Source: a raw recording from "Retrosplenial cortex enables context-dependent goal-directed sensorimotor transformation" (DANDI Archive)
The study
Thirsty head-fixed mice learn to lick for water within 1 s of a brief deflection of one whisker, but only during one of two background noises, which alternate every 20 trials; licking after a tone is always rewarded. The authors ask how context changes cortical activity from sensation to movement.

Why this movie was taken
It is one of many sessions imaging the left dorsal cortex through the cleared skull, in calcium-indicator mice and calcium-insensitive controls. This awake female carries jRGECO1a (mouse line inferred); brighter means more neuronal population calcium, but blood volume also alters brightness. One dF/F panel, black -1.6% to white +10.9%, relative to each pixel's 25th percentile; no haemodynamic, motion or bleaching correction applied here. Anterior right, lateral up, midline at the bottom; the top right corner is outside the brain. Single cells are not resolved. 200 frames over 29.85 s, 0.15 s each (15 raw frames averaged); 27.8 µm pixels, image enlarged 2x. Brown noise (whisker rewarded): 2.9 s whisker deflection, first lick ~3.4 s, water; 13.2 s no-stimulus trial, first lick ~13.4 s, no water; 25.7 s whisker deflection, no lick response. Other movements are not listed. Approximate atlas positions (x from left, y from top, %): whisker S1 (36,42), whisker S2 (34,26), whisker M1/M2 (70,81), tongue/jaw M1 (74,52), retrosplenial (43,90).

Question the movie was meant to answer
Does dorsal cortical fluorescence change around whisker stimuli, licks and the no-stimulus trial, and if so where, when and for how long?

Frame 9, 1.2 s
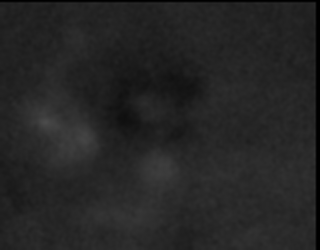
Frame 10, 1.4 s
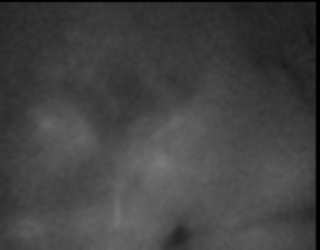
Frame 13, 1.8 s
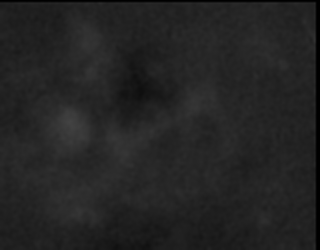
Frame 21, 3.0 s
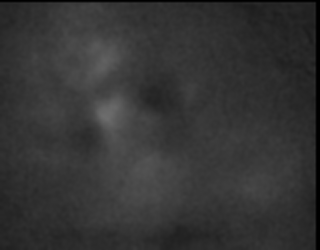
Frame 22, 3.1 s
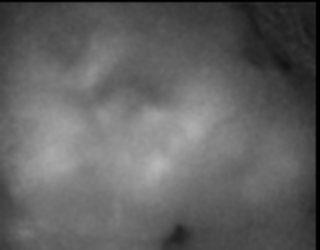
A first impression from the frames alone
Sharply bounded, area-sized silences switch on and off within one or two frames in an awake cortex. Seen: posterior cortex repeatedly drops to or below -1.6% (0.8, 9.3, 10.2, 10.8, 14.6, 19.2, 20.4 s). At 14.6 s the silent zone is a compact oval with an abrupt edge while the rest of cortex is nearly unchanged. Established: blood volume usually changes over about a second or more, and a calcium-insensitive mouse varied here by only about 1% per frame according to the notes. Inference: these may be local synchronous off-states (local down states or active inhibition) confined to one area while the animal still performs a task. The floor clips true depth and steepens the apparent edge.

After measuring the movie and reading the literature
Brief area-sized dips in posterior cortex at rest
In one mouse, a patch at the back of the cortex, probably visual cortex, repeatedly dimmed for 0.15 to 0.6 seconds during quiet moments; the dips look more like the low side of ordinary ongoing activity than a separate switched-off state, and the hard black edge comes partly from the display floor.

Cortex at rest is not quiet; each area's activity wanders up and down. The question is whether these posterior 'silences' are something more: an area switching off in an awake animal. The tests that would decide this (spikes, unclipped 100 Hz fluorescence, pupil) could not be run, so the mechanism is untested.

Seen: in this mouse a posterior patch dips well below its baseline in nine runs of one to four frames, and is the deepest site in seven of nine. Recovery can exceed 2.5% within one frame, more than twice the largest change in two movies of a calcium-insensitive mouse. That mouse does cross the dip threshold three times, but shallowly and broadly. Calcium is therefore the likelier source, from one control mouse and without haemodynamic correction. Visual cortex is inferred from position only.

Repetition is narrower than it first looked. A second clip of the same mouse shows it in 13 of 16 dips; PB190 in 3 of 6; PB174 in only 1 of 4. The finding is firm for one mouse.

Averaging 15 frames, subtracting a percentile and clipping cannot create a moving local dip, but they shape how it looks. Zero means the 25th percentile, not no firing. The black oval at 14.6 s is flat because it is clipped; its raw edge slope resembles an unclipped dip's and is below a bright event's. Against me, relative edges are steeper in dips than in that bright event, and capping the bright event did not reproduce the effect. Averaging also means a 3-6 Hz rhythm would be aliased.

Is it a separate state? In the main clip's quiet frames the signal is symmetric (skew 0.07), dips and peaks are alike in size, and their maps overlap (r 0.80; 0.90 in the same mouse's other clip). Against this, PB190 is skewed downward (-0.84), PB174's maps hardly overlap (0.28), and clipping blunts the test. Dips fall when anterior cortex is low (9 of 9 here, but 9 of 16 in rec_16213880), partly because the areas share a signal; one of nine starts within 1 s after a listed event.

Nearest print: in task mice, widefield low-frequency fluctuation in visual cortex is stronger in disengagement, reflects local spiking, and states are continuous (PMC7758730); 5-Hz V1 bouts with retrosplenial partners are known too (PMC12894671). The passages of the source paper I searched do not mention these dips. Only single sub-second troughs in this indicator and task are left as new.

Commitment: troughs of ordinary area-level fluctuation, about 70%; discrete off-state, about 15%.

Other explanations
Discrete local off-state (local down state or active inhibition): about 15%. FOR: sub-second, area-confined, in quiet frames; negative skew in PB190; floor-clipping hides the needed evidence. AGAINST: no skew in main or rec_16213880, variable shape, overlap with peak maps. Needed test: unclipped 100 Hz amplitude histogram plus spikes; cannot be run here.
Aliased 3-6 Hz visual rhythm: a sub-type of the favoured account. FOR: on-off alternation f67-f73; medial strip dims too in f67 and f70. AGAINST: power after removing the global signal is mostly 0.3-1 Hz (68%); patch-medial coupling (0.43, 0.30, 0.32, 0.35) exceeds patch-wS1 coupling (0.29, 0.38, 0.31, 0.48) in only 2 of 4 clips, marginally in one. Nyquist 3.3 Hz prevents a test.
Blood volume or movement as main cause: about 8%. AGAINST: largest one-frame patch change in tdTomato 1.19% versus over 2.5% in main; high-pass SD 0.29-0.31% versus 0.82-1.46%. FOR: tdTomato also crosses the dip threshold, 1 and 2 runs, and has negative quiet skew (-0.40, -0.47). One control mouse only; no correction applied.
Display or processing artefact as whole explanation: under 2%; it supplies the flat floor and probably much of the edge.
Blink, eye movement or light change driving visual cortex: about 5%; untested.

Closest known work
Nearest: PMC7758730 (opened passages): widefield GCaMP in task mice; low-frequency fluctuations in visual cortex are stronger in disengagement and reflect local spiking; states called continuous, not discrete. Same: task mice, widefield calcium, visual cortex, low-engagement fluctuation. Differs: GCaMP, 3-6 Hz power not single troughs, visual/auditory tasks, effect mostly global. Left as new: only individual sub-second, area-sized troughs in jRGECO1a during a whisker task.
PMC12894671 (opened passages): spontaneous 5-Hz V1 bouts; evoked bouts hyperpolarise the V1 pyramidal population each cycle and co-occur in RSC. Differs: voltage, about 5 Hz, no task.
PMC6510533 (opened passages): ongoing area-wide calcium and voltage fluctuations in a detection task. Differs: not about dips.
PMC12632314 (opened passages): cites spontaneous 'local sleep' in long wakefulness; itself induced OFF periods, with unit recording.
PMC5444901 (abstract only): up/down states in quiet wakefulness.

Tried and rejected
Duplicate frames: none. First dip map mixed in troughs after bright events; redone on threshold dips and quiet-time peaks, which lowered main overlap from 0.93 to 0.80 and PB174 from 0.70 to 0.28. My first claim of repeats in 3 of 3 is withdrawn. Capping a bright event did not steepen its edge. Floor-frame counts in the other movies are unusable (all 200 frames pass, because of dark borders). The 20-80% edge widths from a check scatter widely (12.5-33 px) and do not separate dips from bright events. rec_16213880 has hair-like streaks across the patch; dips extend outside them. Not runnable: unclipped full-rate data, registration, pupil, spikes.

